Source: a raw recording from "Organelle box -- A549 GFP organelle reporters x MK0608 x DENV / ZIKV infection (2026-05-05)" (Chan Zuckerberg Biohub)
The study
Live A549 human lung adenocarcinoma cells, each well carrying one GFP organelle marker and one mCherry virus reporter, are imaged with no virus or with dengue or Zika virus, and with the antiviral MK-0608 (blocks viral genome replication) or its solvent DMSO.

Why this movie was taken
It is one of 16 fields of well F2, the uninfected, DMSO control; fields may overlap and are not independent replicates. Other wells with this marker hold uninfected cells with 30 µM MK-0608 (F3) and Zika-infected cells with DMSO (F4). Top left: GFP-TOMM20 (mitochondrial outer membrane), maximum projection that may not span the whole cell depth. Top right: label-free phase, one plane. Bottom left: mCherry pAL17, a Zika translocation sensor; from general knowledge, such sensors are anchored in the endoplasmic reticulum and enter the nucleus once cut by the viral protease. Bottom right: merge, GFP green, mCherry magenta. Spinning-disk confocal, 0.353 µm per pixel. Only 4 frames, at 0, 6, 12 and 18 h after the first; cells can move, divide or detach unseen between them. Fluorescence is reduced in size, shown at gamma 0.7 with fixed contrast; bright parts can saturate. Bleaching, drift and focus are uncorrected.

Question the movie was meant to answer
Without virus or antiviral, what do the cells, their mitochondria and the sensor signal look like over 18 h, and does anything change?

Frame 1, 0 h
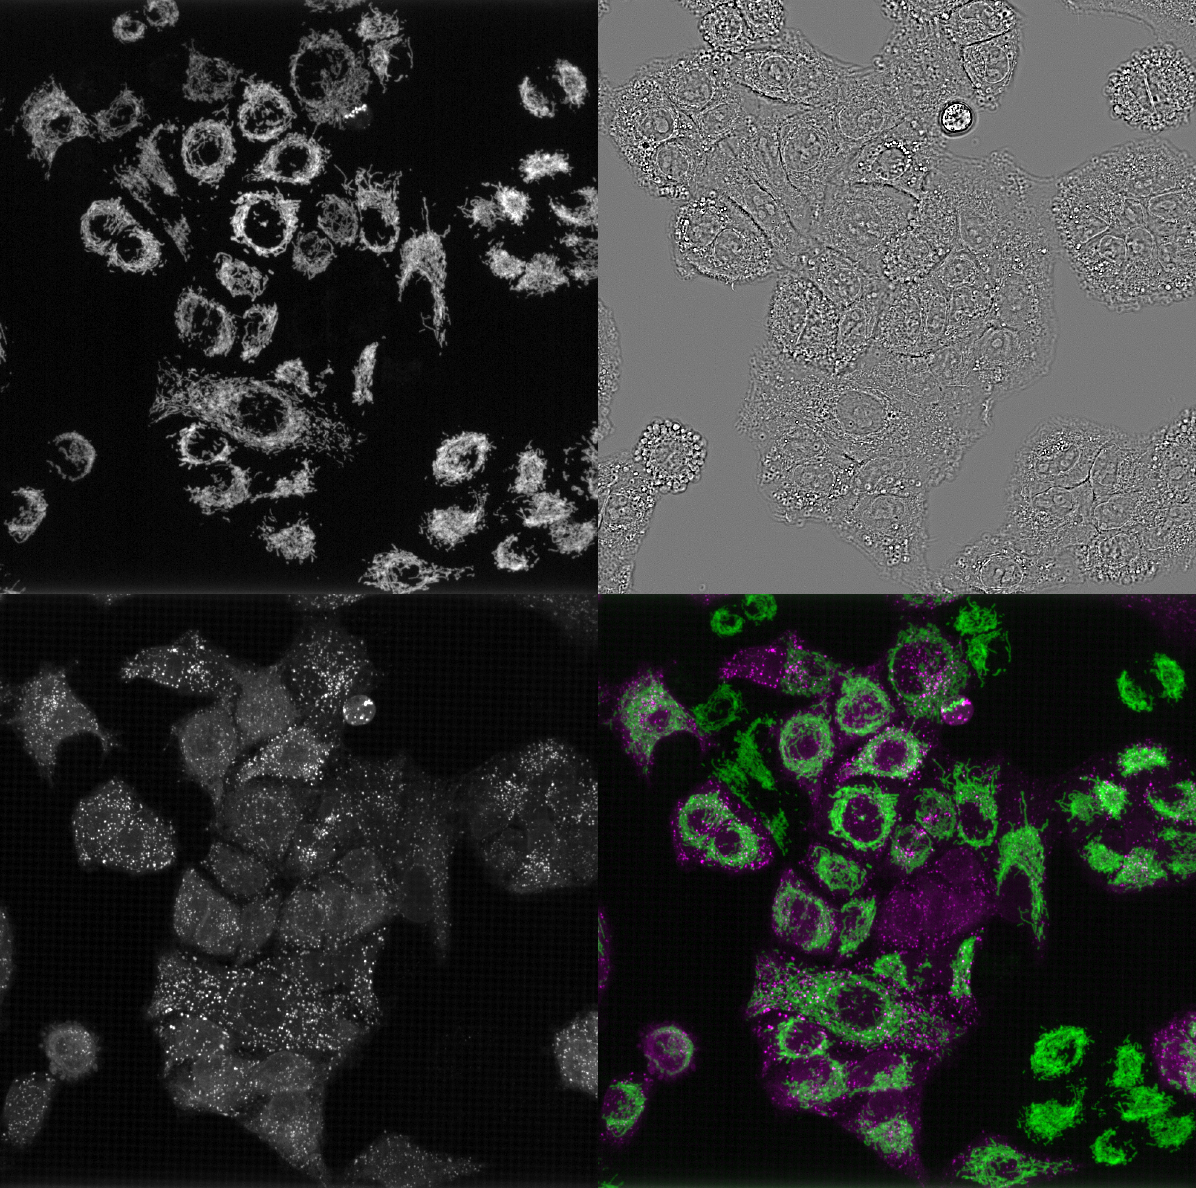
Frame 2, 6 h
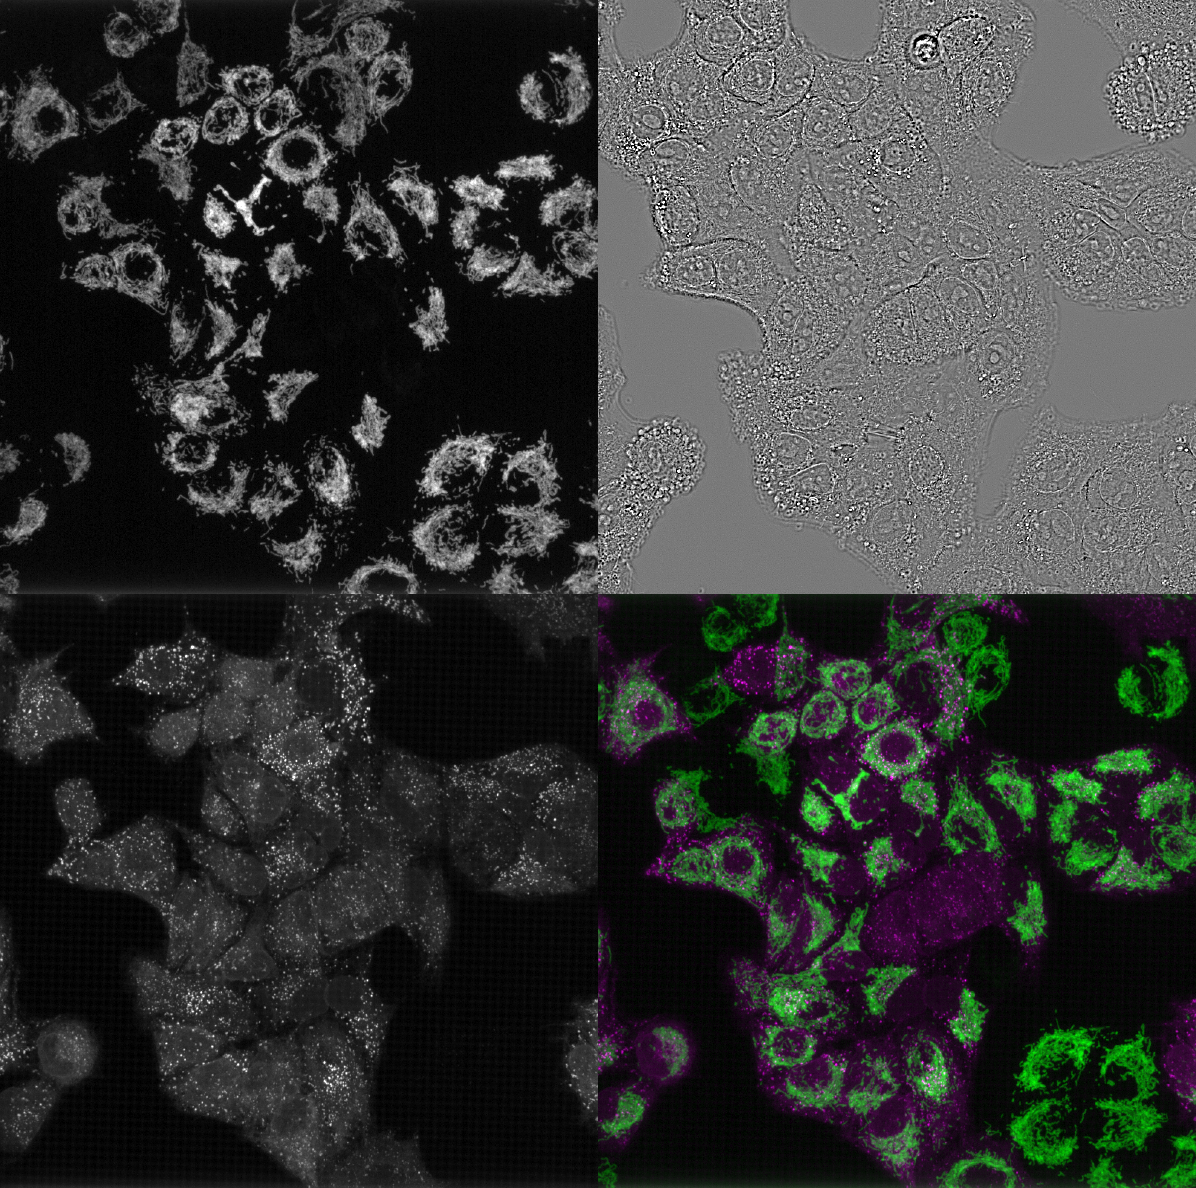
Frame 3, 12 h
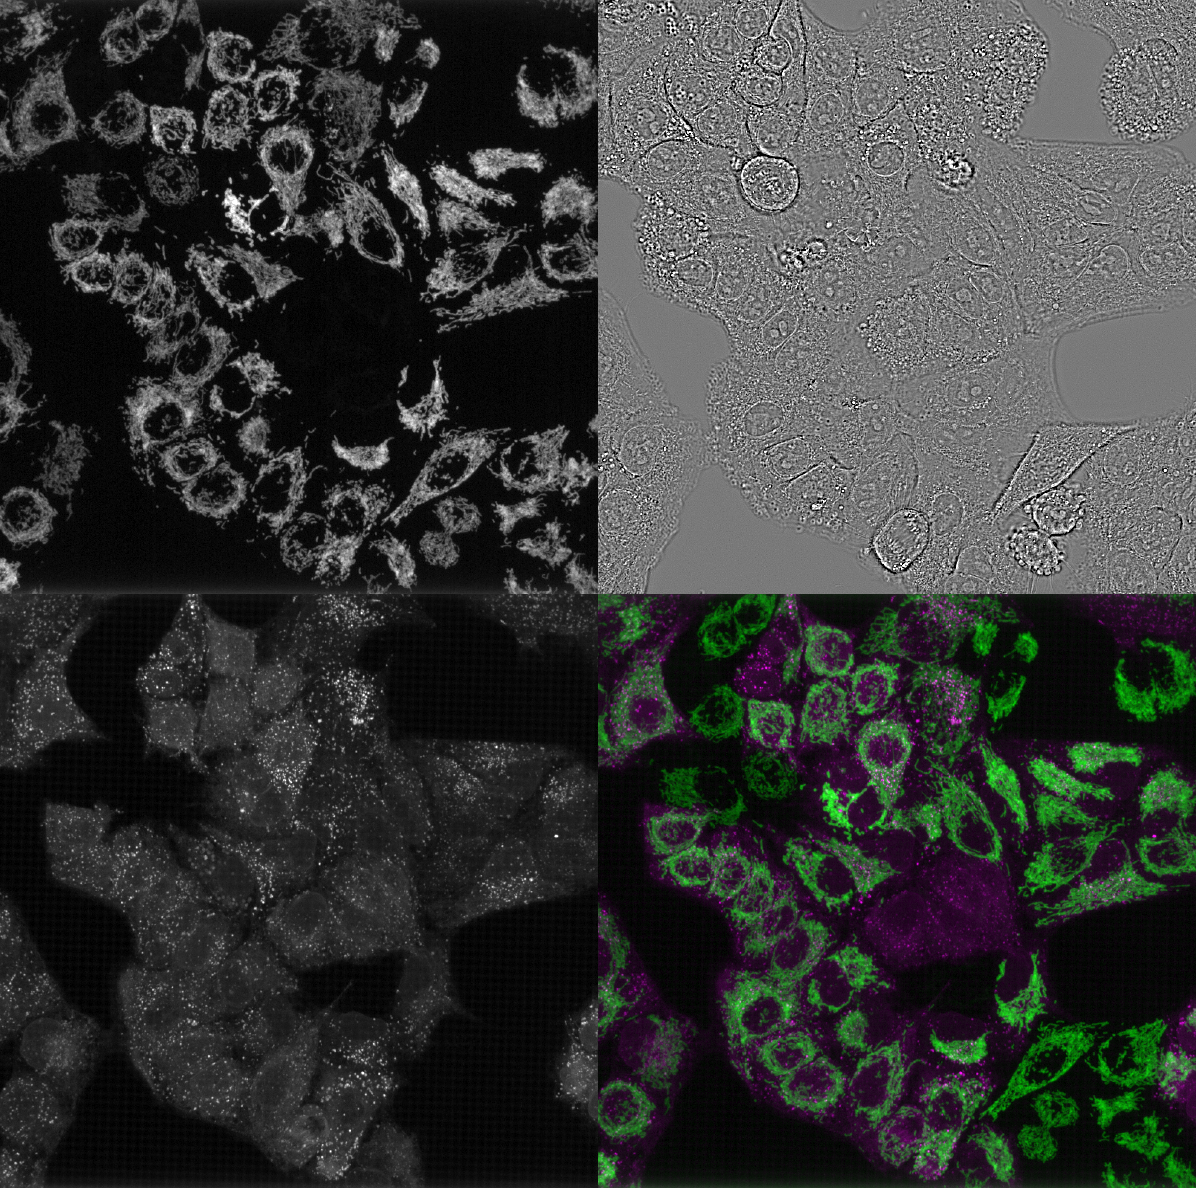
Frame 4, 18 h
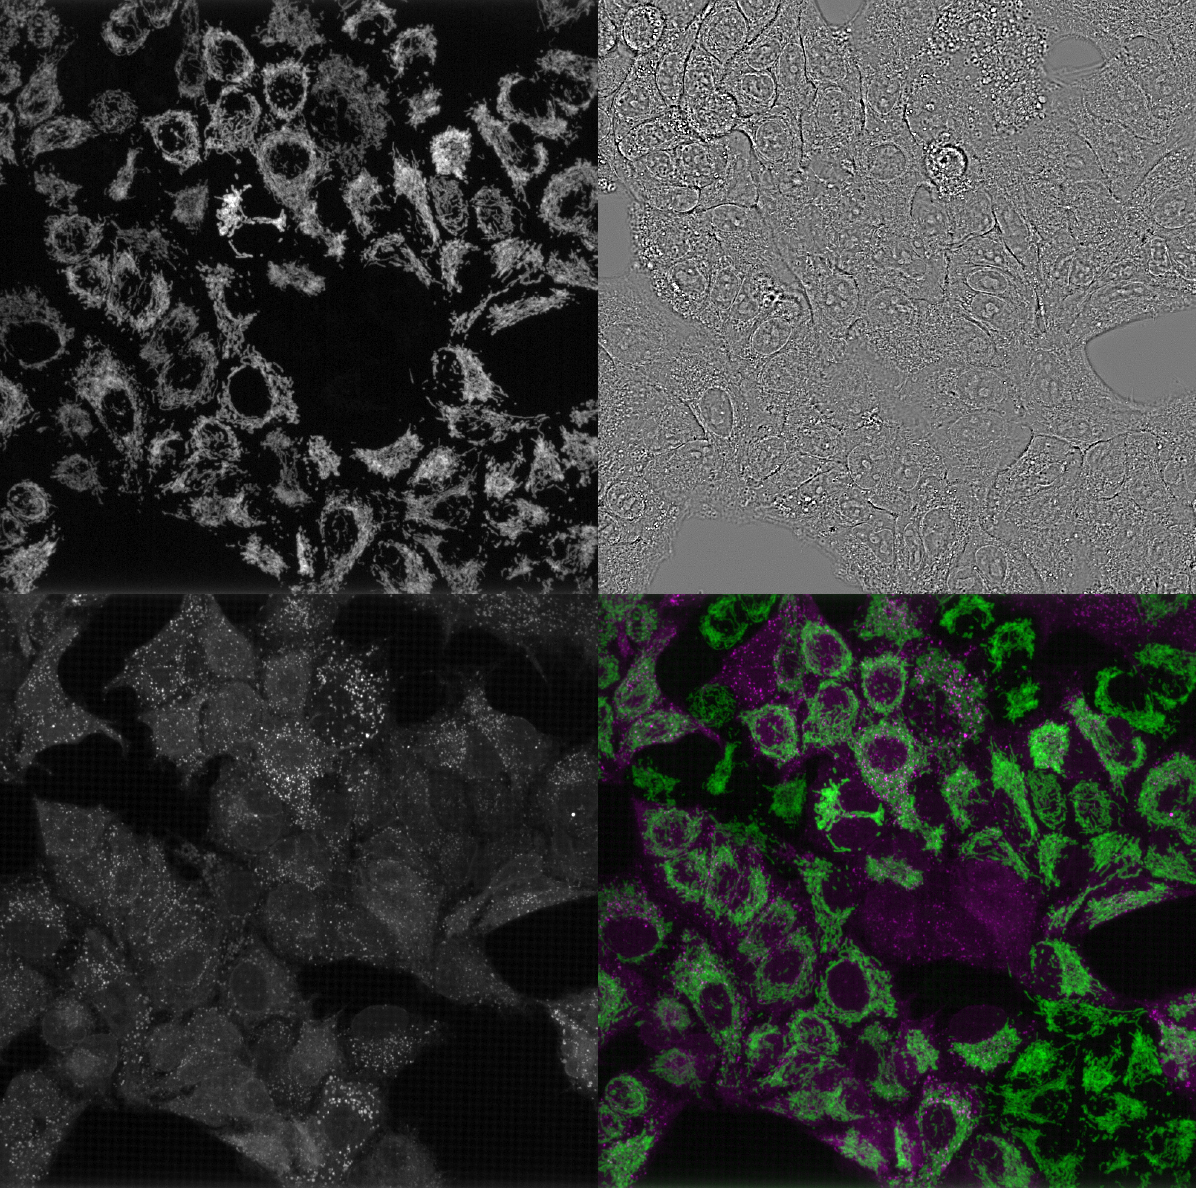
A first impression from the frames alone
One cell seems to turn a bright perinuclear TOMM20 network into a thick, branched mass and keep it for at least 12 h. Seen: one of the brightest TOMM20 rings at 0 h is followed in nearly the same place by a very bright, thick-armed mass. The mass changes shape at every later frame and never returns to fine threads, while its neighbours stay threadlike. Phase shows flat cytoplasm around it, and at 18 h a branch runs between two nuclei. Known: excess outer-membrane protein can cluster mitochondria around the nucleus, and mitochondria fill the space between nuclei in binucleate cells. Inference: a living cell with overexpression-driven clumping, possibly after failed division between 0 and 6 h. The continued reshaping suggests the mass is still moved or remodelled rather than being inert debris. Damaged, stalled mitochondria or an engulfed remnant remain possible.

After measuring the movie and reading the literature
Mitochondria packed between two nuclei, perhaps after division
In one untreated cell, what looked like a clump of mitochondria is better read as mitochondria crowded into the gap between two nuclei of a living cell, which probably arose when a one-nucleus cell divided faultily between two frames.

This is one cell in one of six movies opened. No DNA dye, membrane dye, z-stack or intermediate frame was available, so nuclear number and descent are inferred.

The first reader saw a bright TOMM20 ring become a Y, then clumps with an arc, then clumps with a branch, and proposed overexpression clumping, possibly after failed division. The sequence is real. The remnant is the brightest mitochondrial region in its field at 6 and 12 h and, barely, at 18 h; the ring was only among the brightest. Drift and saturation are small. Two descriptions do not hold: the mass is no wider at maximum than the ring was, and tubules reappear by 12-18 h. Projection can also fuse neighbouring tubules into a solid shape.

The mCherry sensor, in the ER, outlines nuclei. In all three later frames it shows two inside one cell, clearly at 6 and 18 h, with the upper one faint at 12 h. The Y fills the seam and notches between them, the arcs follow an envelope, and the bar runs along the seam. At 6 and 18 h the ER and GFP peak together between two dim nuclei; at 12 h the ER seam is weak. So the mass is best read as crowded cytoplasm between apposed nuclei in a living cell, reshaped as they move. This makes debris or an engulfed remnant unlikely.

A compact bright cell lies across a dark cleft at 6 h. It and the Y are the only two of 68 regions above 0.43, and their GFP sums to 929 against the ring's 974. That suggests sisters, but 5 of 73 neighbour pairs match the ring's total by chance, so the sum alone is weak. The compact cell's nucleus was not outlined and its fate is unknown. The remnant's GFP later rises to 666, which a re-fusion or new synthesis could explain. Plain cytokinesis failure beside an unrelated cell remains a serious rival.

Overexpression is a weak main cause: other movies hold as many as 10 regions above 0.40 in a frame without a branched mass, although bright F2_7 cells do become compact. One cell in F4_8 has a thin mitochondrial septum between two nuclear holes.

The record has no paper and does not mention this. The nearest paper opened, PMC13267767, reports multinuclear daughters after multipolar segregation; PMC13325660 reports spontaneous tripolar mitosis with cytokinesis failure. Neither, in the passages read, shows mitochondria. What remains is one clear picture of a known kind of event. The archive's virtual nucleus and membrane channels could settle the nuclear count.

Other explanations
1. Simple cytokinesis failure, one mother to one binucleate cell, compact neighbour unrelated: about 0.28. For: common; needs no third nucleus. Against: GFP would halve (974 to 490), and no other bright region (above 0.36) lies near the ring at 0 h to be the neighbour's source. A projection that misses depth could produce the drop.
2. TOMM20 overexpression clumping as main cause: about 0.05. For: the cell is among the brightest. Against: bright cells in F3_8 stay as rings or granular networks and bright F2_7 cells compact without branching; the F2_7 cells do show that very bright cells can look compact, so a contribution is not excluded. By-eye comparison, not a statistical test.
3. Engulfed remnant or dead mitochondria: about 0.03. Against: nuclear outlines, spread cytoplasm and tubules at 12-18 h. Potential untested.
4. Two touching cells with mitochondria at the boundary: about 0.08. Against: the neighbouring contact at 6 h is a dark mCherry cleft, while this seam is bright. The seam is weak at 12 h.
5. Added event, re-fusion of the compact cell by 12 h: about 0.15. For: remnant GFP rises 490 to 666 and the compact cell is no longer seen. Against: only two nuclei at 12-18 h. It may have died (debris in phase at 12 h), left, or be the dimmer cell near (205,265).
6. A different cell replaced the ring cell: about 0.1.

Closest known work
Nearest: PMC13267767 (searched passages read): HCT116 after drug-induced genome doubling; daughters of multipolar segregation often fuse into multinuclear daughters, and two-daughter outcomes occur. Same: possible two-cell outcome with a multinucleate daughter. Differs: induced, histone label, no mitochondria.
PMC13325660 (passages read): spontaneous tripolar mitosis in MCF10A at about 1-2%, with cytokinesis failure during or after it. No organelles in the passages read.
PMC5438690 (passages read): cytokinesis failure gives binucleate cells, also counted in 2D cultures; the mitochondria query returned no passage.
PMC6721694 (passages read): heat-induced multipolar division, cytokinesis failure, cell fusion.
PMC2289843 (passages read): chromosome segregation in multipolar cancer mitoses.
PMC8301041 (passages read): Tom20 perinuclear gradient forms right after division in Vero cells; relevant to dense perinuclear TOM20.
PMC554097 (opened, no match for mitochondria or Golgi).
PMC13224007, PMC12174339 (abstracts only): perinuclear mitochondrial clustering with motor imbalance or aneuploidy.
Left as new: only this picture of TOMM20 crowded between two nuclei after a probable faulty division, in one cell.

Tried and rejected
Drift, saturation and display scaling: too small to create the object. Projection: flattening in z can merge tubules into a solid mass, lose out-of-range signal and bias the integrated totals, so neither 'thick' nor GFP conservation is firm; it would not create two nuclear outlines in the mCherry panel with GFP in the seam at 6 and 18 h. The 6 h interval hides the division. Thick-bright-object detector in six movies: also fires on ordinary compact bright cells, so not used for rarity. GFP conservation control: 5 of 73 neighbour pairs match by chance, so weakened. Phase alone did not outline the two nuclei. Bleach correction of later totals not relied on: the field median is also lowered by spreading dim cells. Brightness as predictor of clumping: by eye only; other movies hold up to 10 regions above 0.40 per frame without a branched mass, a point against.

